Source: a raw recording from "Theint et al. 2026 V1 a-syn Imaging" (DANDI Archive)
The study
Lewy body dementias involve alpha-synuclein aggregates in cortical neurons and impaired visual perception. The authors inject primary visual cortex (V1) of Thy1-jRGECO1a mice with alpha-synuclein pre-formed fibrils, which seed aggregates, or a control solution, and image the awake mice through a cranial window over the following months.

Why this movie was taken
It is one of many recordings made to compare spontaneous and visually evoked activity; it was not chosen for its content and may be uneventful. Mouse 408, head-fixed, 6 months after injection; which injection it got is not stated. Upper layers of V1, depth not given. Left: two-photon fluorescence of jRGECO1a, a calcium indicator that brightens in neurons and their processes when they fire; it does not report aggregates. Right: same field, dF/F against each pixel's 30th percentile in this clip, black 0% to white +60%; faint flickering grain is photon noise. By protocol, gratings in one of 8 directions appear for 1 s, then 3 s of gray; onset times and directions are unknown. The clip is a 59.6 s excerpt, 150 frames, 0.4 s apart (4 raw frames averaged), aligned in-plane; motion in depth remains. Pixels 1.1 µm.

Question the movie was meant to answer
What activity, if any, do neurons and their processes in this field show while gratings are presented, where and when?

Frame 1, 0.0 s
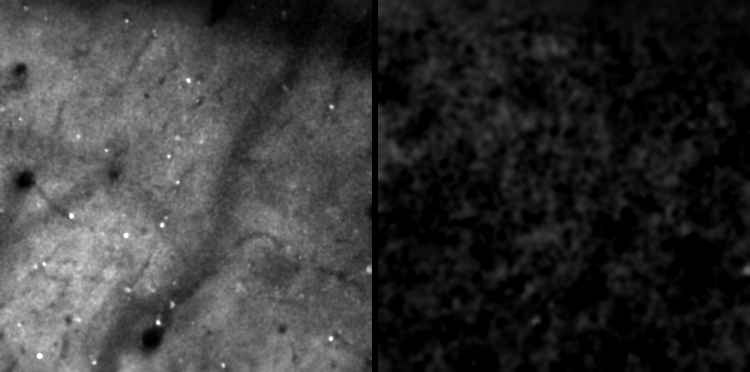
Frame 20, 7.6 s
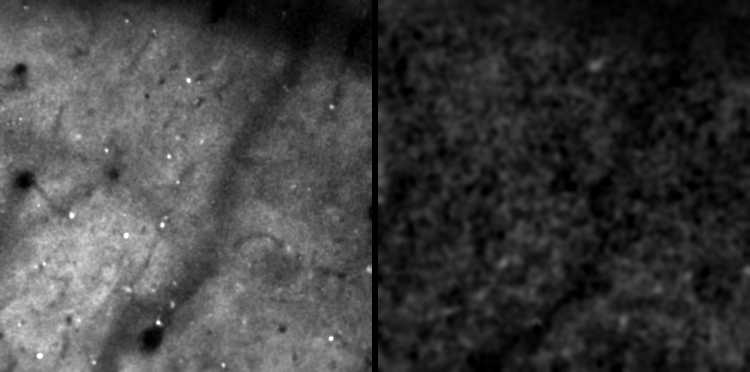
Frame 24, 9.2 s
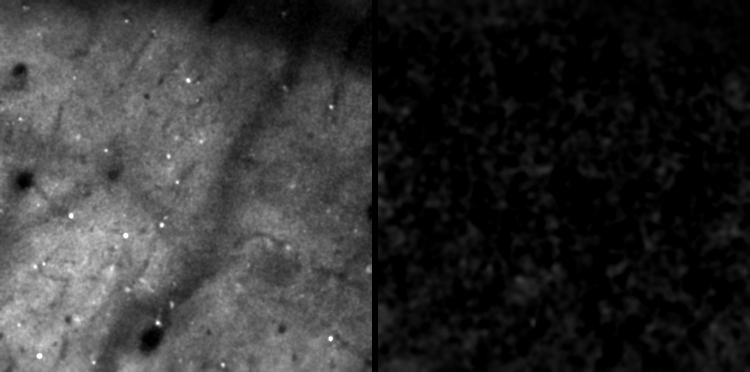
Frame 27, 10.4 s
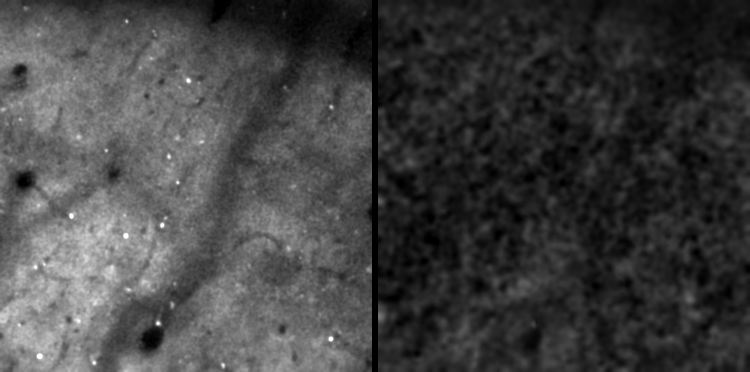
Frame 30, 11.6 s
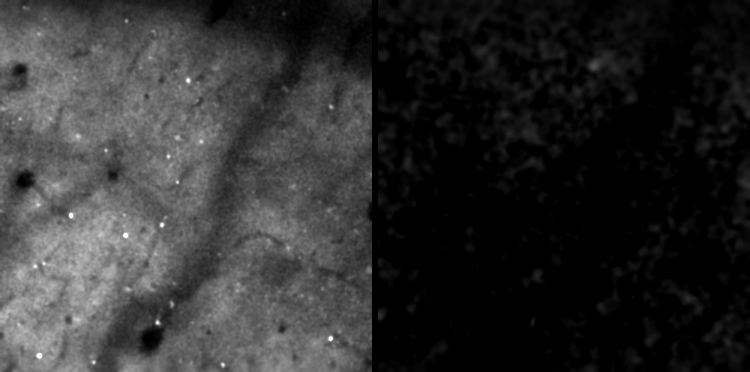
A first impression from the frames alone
The vessel follows every 4 s cycle while bulk neuropil calcium does not. Seen: the shadow widens late in each 4 s block, including the block spanning the long quiet spell (27.2-31.2 s), whereas shared neuropil rises come at irregular times. Established: brief sensory stimulation can dilate arterioles. Inference: the dilation may be driven by neurons unseen here, such as deeper pyramidal cells, interneurons without the Thy1 indicator, or a few tuned processes. Regular stimulation may also entrain a vasomotor oscillation. Either would make the vessel a more reliable stimulus readout than this neuropil. A stimulus-locked brain movement remains possible.

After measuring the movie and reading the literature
Vessel shadow widens every four-second stimulus cycle
A vessel over a mouse's visual cortex, seen as a shadow, was darker and wider late in 15 of 15 four-second grating cycles while average tissue brightness hardly followed; ordinary activity-driven vessel dilation is the likeliest cause, but was not tested directly.

The tests that would settle this could not be run: there is no plasma dye, stimulus log, omitted grating or running record. What follows is one vessel over 15 cycles.

A wide shadow crosses the field, cast by a vessel above the imaged plane. The first reader said it widens late in each 4 s cycle while neuropil does not follow. The vessel half holds. Shadow depth and width have their strongest rhythm at 0.25 Hz, at one phase (ITPC 0.84 and 0.82), with or without the two largest events, and autoregressive surrogates rarely match it. The shadow is darker late than mid-cycle in 15 of 15 cycles and in at least 14 of 15 in three segments. Its edges move in opposite directions, about half a pixel each, as dilation requires. Motion proxies leave most of the depth rhythm (ITPC 0.88); adding dark-corner brightness lowers it to 0.61, with 15 of 15 cycles still in the same direction. Width measures weaken more, to about 0.5.

The neuropil half holds for the field median (ITPC 0.36) and, without correction, for tissue tiles (0.38-0.51 against 0.70 for vessel tiles). Once the shared fluctuation is removed, tissue away from the vessel carries a repeatable 4 s pattern: 292 of 2,881 tiles lock, against at most 15 at control frequencies, with consistency 0.95 against 0.75 at matched tile number. The pattern survives removal of gain, leak, shift and defocus terms. I infer it is a weak local grating response; occlusion or motion may contribute. So unseen neurons are not required, but are not excluded.

In this clip, field brightness leads vessel darkening by about 0.8 s outside the rhythm. That lead does not clearly repeat, and in the second 6-month clip the order is reversed.

Vessel or dark-region locking repeats in two of four other grating movies, both from the same mouse; two of four shadows lock at 4 months. Mice 627 and 323 show none, and black screen shows none in 2 regions without a matching vessel. I claim nothing beyond mouse 408, whose injection is unknown.

Ordinary functional hyperemia is the best explanation (about 72%), inferred from period and shape rather than tested. An entrained vasomotor rhythm cannot be separated from it. The nearest paper, PMC11023696, reports 0.25 Hz visually locked vasomotion read from vessel shadows; PMC12119086 reports vessel dilation and occlusion in two-photon V1 imaging. The source paper could not be read. What is left as new is a comparison in the same pixels, with a practical warning that vessel shadows here can carry a stimulus-locked, non-calcium brightness change.

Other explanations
1. Neurons unseen here drive the dilation with little local involvement, about 10-12%: not excluded; raw neuropil is less locked than the vessel, but a tissue pattern exists once shared fluctuation is removed.
2. Self-sustained vasomotion entrained by the stimulus, about 8%: omitted gratings are needed. A free rhythm that happens to sit at 0.25 Hz is unlikely (AR p < 0.01, phase kept over 15 cycles).
3. Stimulus-locked movement, about 5%: edges move in opposite directions and motion proxies remove little of the depth rhythm. But local windows show up to 0.15 px cycle-average displacement, about 3-5 standard errors, and there is no z reference.
4. Screen light leak, about 2% for the vessel: the dark corner locks (2.5 units, ITPC 0.68) but peaks at 2.4 s, would make a shadow shallower, and is several-fold too small. It does explain 21% of the spatial variance of the tissue step over all far tiles, 2% in the interior.
5. Arousal or pupil change at each grating: untestable.
6. Respiration aliased by frame averaging: not tested; would need one fixed rate for 60 s and is strongly attenuated by the averaging.

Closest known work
NEAREST: PMC11023696 (opened by passages; Plastic vasomotion entrainment, eLife 2024). Same: 0.25 Hz visual drive, awake mouse, vessel 'shadow' readout, V1 included, frequency-locked vasomotion; authors cannot separate spontaneous-type vasomotion from functional hyperemia. Differs: continuously oscillating stripes, locking that appears after training, widefield or fibre recording, no local neuronal calcium beside the vessel in the passages read. Left as new: only a same-pixel comparison of a shadow with surrounding Thy1 calcium, in one clip.
PMC12119086 (opened; eLife 2025): two-photon mouse V1, GFP falls on full-field gratings, vessels dilate to light stimulation and occlude tissue; suggests vessel diameter as a secondary readout. Differs: no 4 s locking.
PMC10676141 (opened): gratings dilate V1 pial arterioles and capillaries in awake mice; calcium often not recordable beside vessels. Differs: 5 s gratings, 20 s intervals, APOE mice.
PMC9780254 (opened): peak arteriole dilation to 1 s whisker stimulation like 5 s. Differs: whisker stimulation, not vision.
PMC7556878 (abstract only): nNOS neurons control arterial dilation.

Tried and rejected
Rejected as causes of the vessel rhythm: light leak (direction, time and size), in-plane shift (edges opposed), the two large events (0.251 Hz without them), broad low-frequency wander (AR(6) surrogates). Flank/flank control ITPC is 0.38. Rejected supports: penetrating-vessel discs lock weakly (ITPC 0.36-0.48); grating onset cannot be borrowed from other movies, whose phases differ. Withdrawn from my first draft: that mixed-sign patches explain the silent mean (regressing out the field mean forces mixed signs, and raw held-out 'down' tiles fall in 6 of 7 cycles with wide scatter), and that the 0.8 s lead is general.
Projection, averaging, excerpting: 4-frame averaging cannot easily make a 4 s period, but blurs onsets by 0.4 s; rigid alignment leaves z motion; a single 60 s excerpt gives only 15 cycles. Measurements used the left panel, not dF/F.

